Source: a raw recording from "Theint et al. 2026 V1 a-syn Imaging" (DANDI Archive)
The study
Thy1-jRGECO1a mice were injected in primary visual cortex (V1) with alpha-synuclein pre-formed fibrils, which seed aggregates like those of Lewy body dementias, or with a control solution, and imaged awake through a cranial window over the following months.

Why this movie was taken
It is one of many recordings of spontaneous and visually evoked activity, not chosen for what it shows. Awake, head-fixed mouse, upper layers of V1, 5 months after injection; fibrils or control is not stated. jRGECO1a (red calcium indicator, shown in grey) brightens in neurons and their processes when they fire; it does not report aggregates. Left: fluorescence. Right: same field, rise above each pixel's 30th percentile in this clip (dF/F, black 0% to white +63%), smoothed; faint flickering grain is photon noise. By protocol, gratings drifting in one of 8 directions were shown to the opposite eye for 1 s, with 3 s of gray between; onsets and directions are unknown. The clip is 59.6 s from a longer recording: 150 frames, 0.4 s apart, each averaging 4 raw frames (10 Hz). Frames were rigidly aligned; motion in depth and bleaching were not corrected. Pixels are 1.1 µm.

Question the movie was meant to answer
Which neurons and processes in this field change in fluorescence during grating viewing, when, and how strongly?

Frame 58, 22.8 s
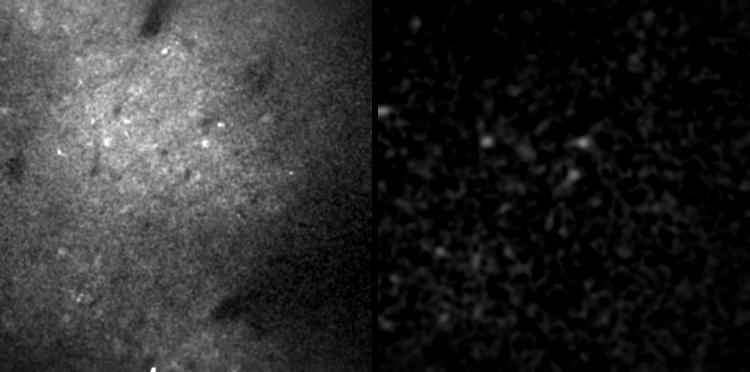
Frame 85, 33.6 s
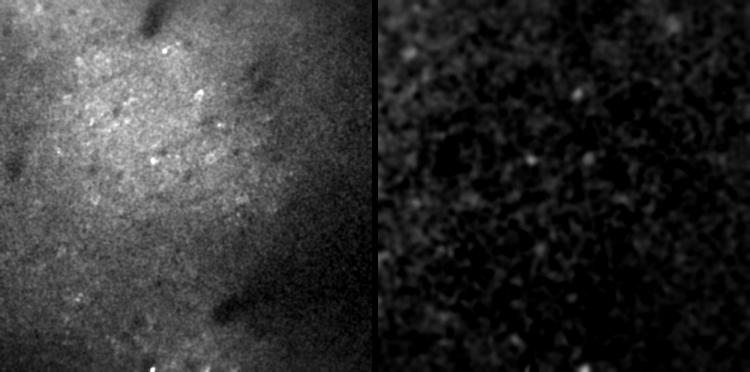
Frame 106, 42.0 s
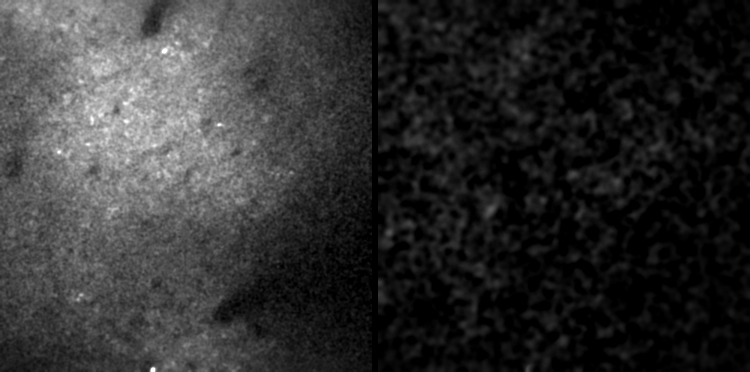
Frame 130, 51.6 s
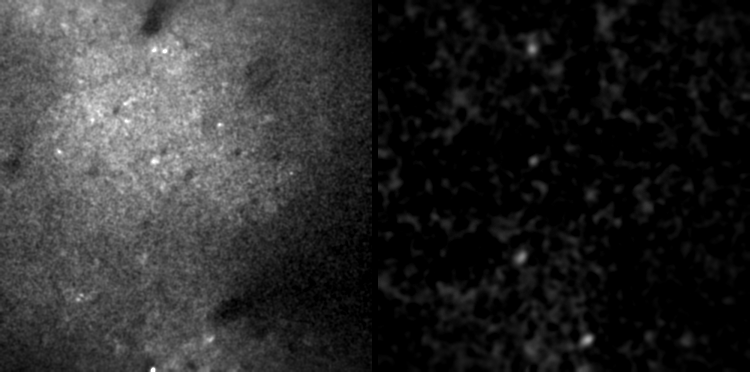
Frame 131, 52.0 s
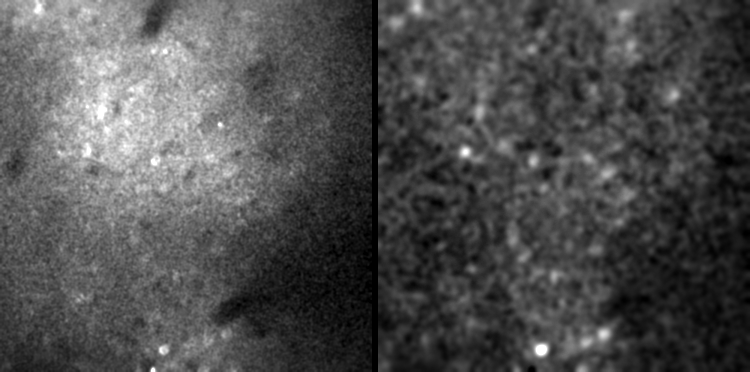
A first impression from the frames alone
One neuron holds a plateau of about 5 to 6 s, far longer than its response to the matching earlier cycle, then is nearly silent for about 15 s. The kymograph shows near-continuous display-ceiling signal from about 34 to 39.5 s, broken near 37 s. The matching cycle 32 s earlier gave only about 1 to 1.5 s (around 4.0 to 4.8 s). Weak events occurred near 12, 24 and 28 s. After the plateau almost nothing shows until a faint event near 56 s, and the 12 s event has no clear partner at 44 s. Thy1-jRGECO1a responses halve in under 0.2 s (PMC6181368), so sustained spiking or sustained calcium entry is needed. Inference: a change in state or gain in one cell, perhaps local hyperexcitability or persistent activity followed by adaptation. It cannot be tied to fibrils.

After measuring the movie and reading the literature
A visual neuron's long burst, half of it repeated
One visual-cortex neuron stayed bright for almost seven seconds: the first part repeats, more strongly, a response seen 32 seconds earlier, the last 2.4 seconds do not repeat, and a neighbour joined that last part.

First, what could not be tested or came out against the reading. There is no stimulus log, pupil or running record, and the injection is unknown, so the cause is untested. The unrepeated part of this burst is the largest of 61 cells, so it is not typical of the clip. Without masking that part, the cell's fit to a 32-s cycle is unremarkable (6 of 69 shifts do as well). One of five grating movies (m693) does not show 32 s among its top lags.

The burst itself is real: 6.8 s above 0.2 dF/F in a ring-shaped soma, without change in focus, alignment or inert spots. It has two parts, divided at 37.2 s.

The first part falls 32 s after an earlier response of the same cell. That response lasted 3.6 s at 0.2 dF/F but only 1.2 s at 0.25, so the first reader's 1-1.5 s holds only at a high threshold. The second showing is stronger, 0.389 against 0.287. The 32-s interval is the strongest lag in the clip and for this cell once the second part is masked (r=0.78, 0 of 69 shifts). It is among the leading lags in 4 of 5 grating movies, the one under study included, and absent in the single spontaneous movie. A fixed order of eight directions is inferred.

The second part, 2.4 s, has no counterpart: 0.44 against 0.031. A neighbour about 66 µm away fires with it, coupled beyond all 135 shifted controls. This argues against a change private to one cell. Yet only 4 of 60 other cells rise by more than 0.1 and the mean does not, so field-wide arousal is not supported either. Locomotion effects that differ between V1 cells are known and remain a possible, untested cause.

The following quiet is 12.4 s below 0.1, close to an earlier 10.8 s, but 16.4 s below 0.15; 8 of 61 cells fall as much. Adaptation is neither shown nor excluded.

Long bouts as such are uncommon but not unique: 4 of 389 cells elsewhere reach 6.8 s at 0.2 dF/F, one without gratings. Half-maximum scoring gives fewer, and only in mouse 13 for 5 s or more.

Processing matters. Averaging four frames hides gaps under 0.4 s, so trains of short events can look continuous. Clipping flattens the top. The clip covers 60 of 150 s, barely two cycles, and other movies may hold bouts cut by its edges. None of this makes the burst, but it can make a plateau from separate bursts. The preprint was unreadable, so absence from it is unproven.

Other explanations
1. Hyperexcitability or persistent firing in this cell, then adaptation: about 15%. For: largest unrepeated excess of 61, stronger repeat, weaker later events. Against: a neighbour joined in; its later mean (0.015, against 0.052 in the matching earlier span) falls, but 8 of 61 cells fall as much or more. 2. A local group of cells selectively switched on: about 8%; see novel case. 3. Two overlapping somata: about 5%; lobes differ at frames 93-94 and 140-144 but two-component NMF gives one cell footprint; the three-component split is confounded by clipping. 4. Slow indicator decay: under 3%; 0.50 falls to 0.04 in about 1.2 s, frames 99-102, and published half-decay is 110-180 ms. 5. Focus or motion artefact: under 2%. Remaining probability: unspecified causes.

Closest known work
Nearest opened: PMC5030095 (passages): awake mouse V1, excitatory calcium responses to gratings grow with locomotion and the effect differs between cells; GCaMP6f, no synuclein injection, no matched single-cell plateau in the passages read. Left as new: only this one example. PMC6181368 (opened, passages): same indicator, V1 gratings, fast decay; anesthetized. PMC4537103 (opened, passages): late tuned V1 responses, but after flashes under about 200 ms. PMC8643497 (opened, passages): altered cortical calcium activity after striatal synuclein seeding; different region and seeding site. Abstracts only: PMC4534383 (shared gain and additive variability, visual cortex) and PMC8397750 (gain variability of episodes across weeks); PMC11733020 (hyperexcitable aggregate-bearing motor cortex neurons).

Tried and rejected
Focus, drift, repeated frames, neuropil bleed; two-soma overlap; rise across the other cells. My first draft called the plateau mostly a repeat and the extra burst ordinary: a check shows that the burst is the largest unrepeated excess of 61, so this was narrowed. I also withdraw the draft's '1 unmatched in 6' for this cell: the matching window allowed frame 13 to count as a partner of the extra burst. The 27 unmatched of 134 events (25 of 57 cells) stand, but the longest scored was 2.0 s, in the neighbour itself. Preprint unavailable; literature searches on prolonged activity gave no matching event.

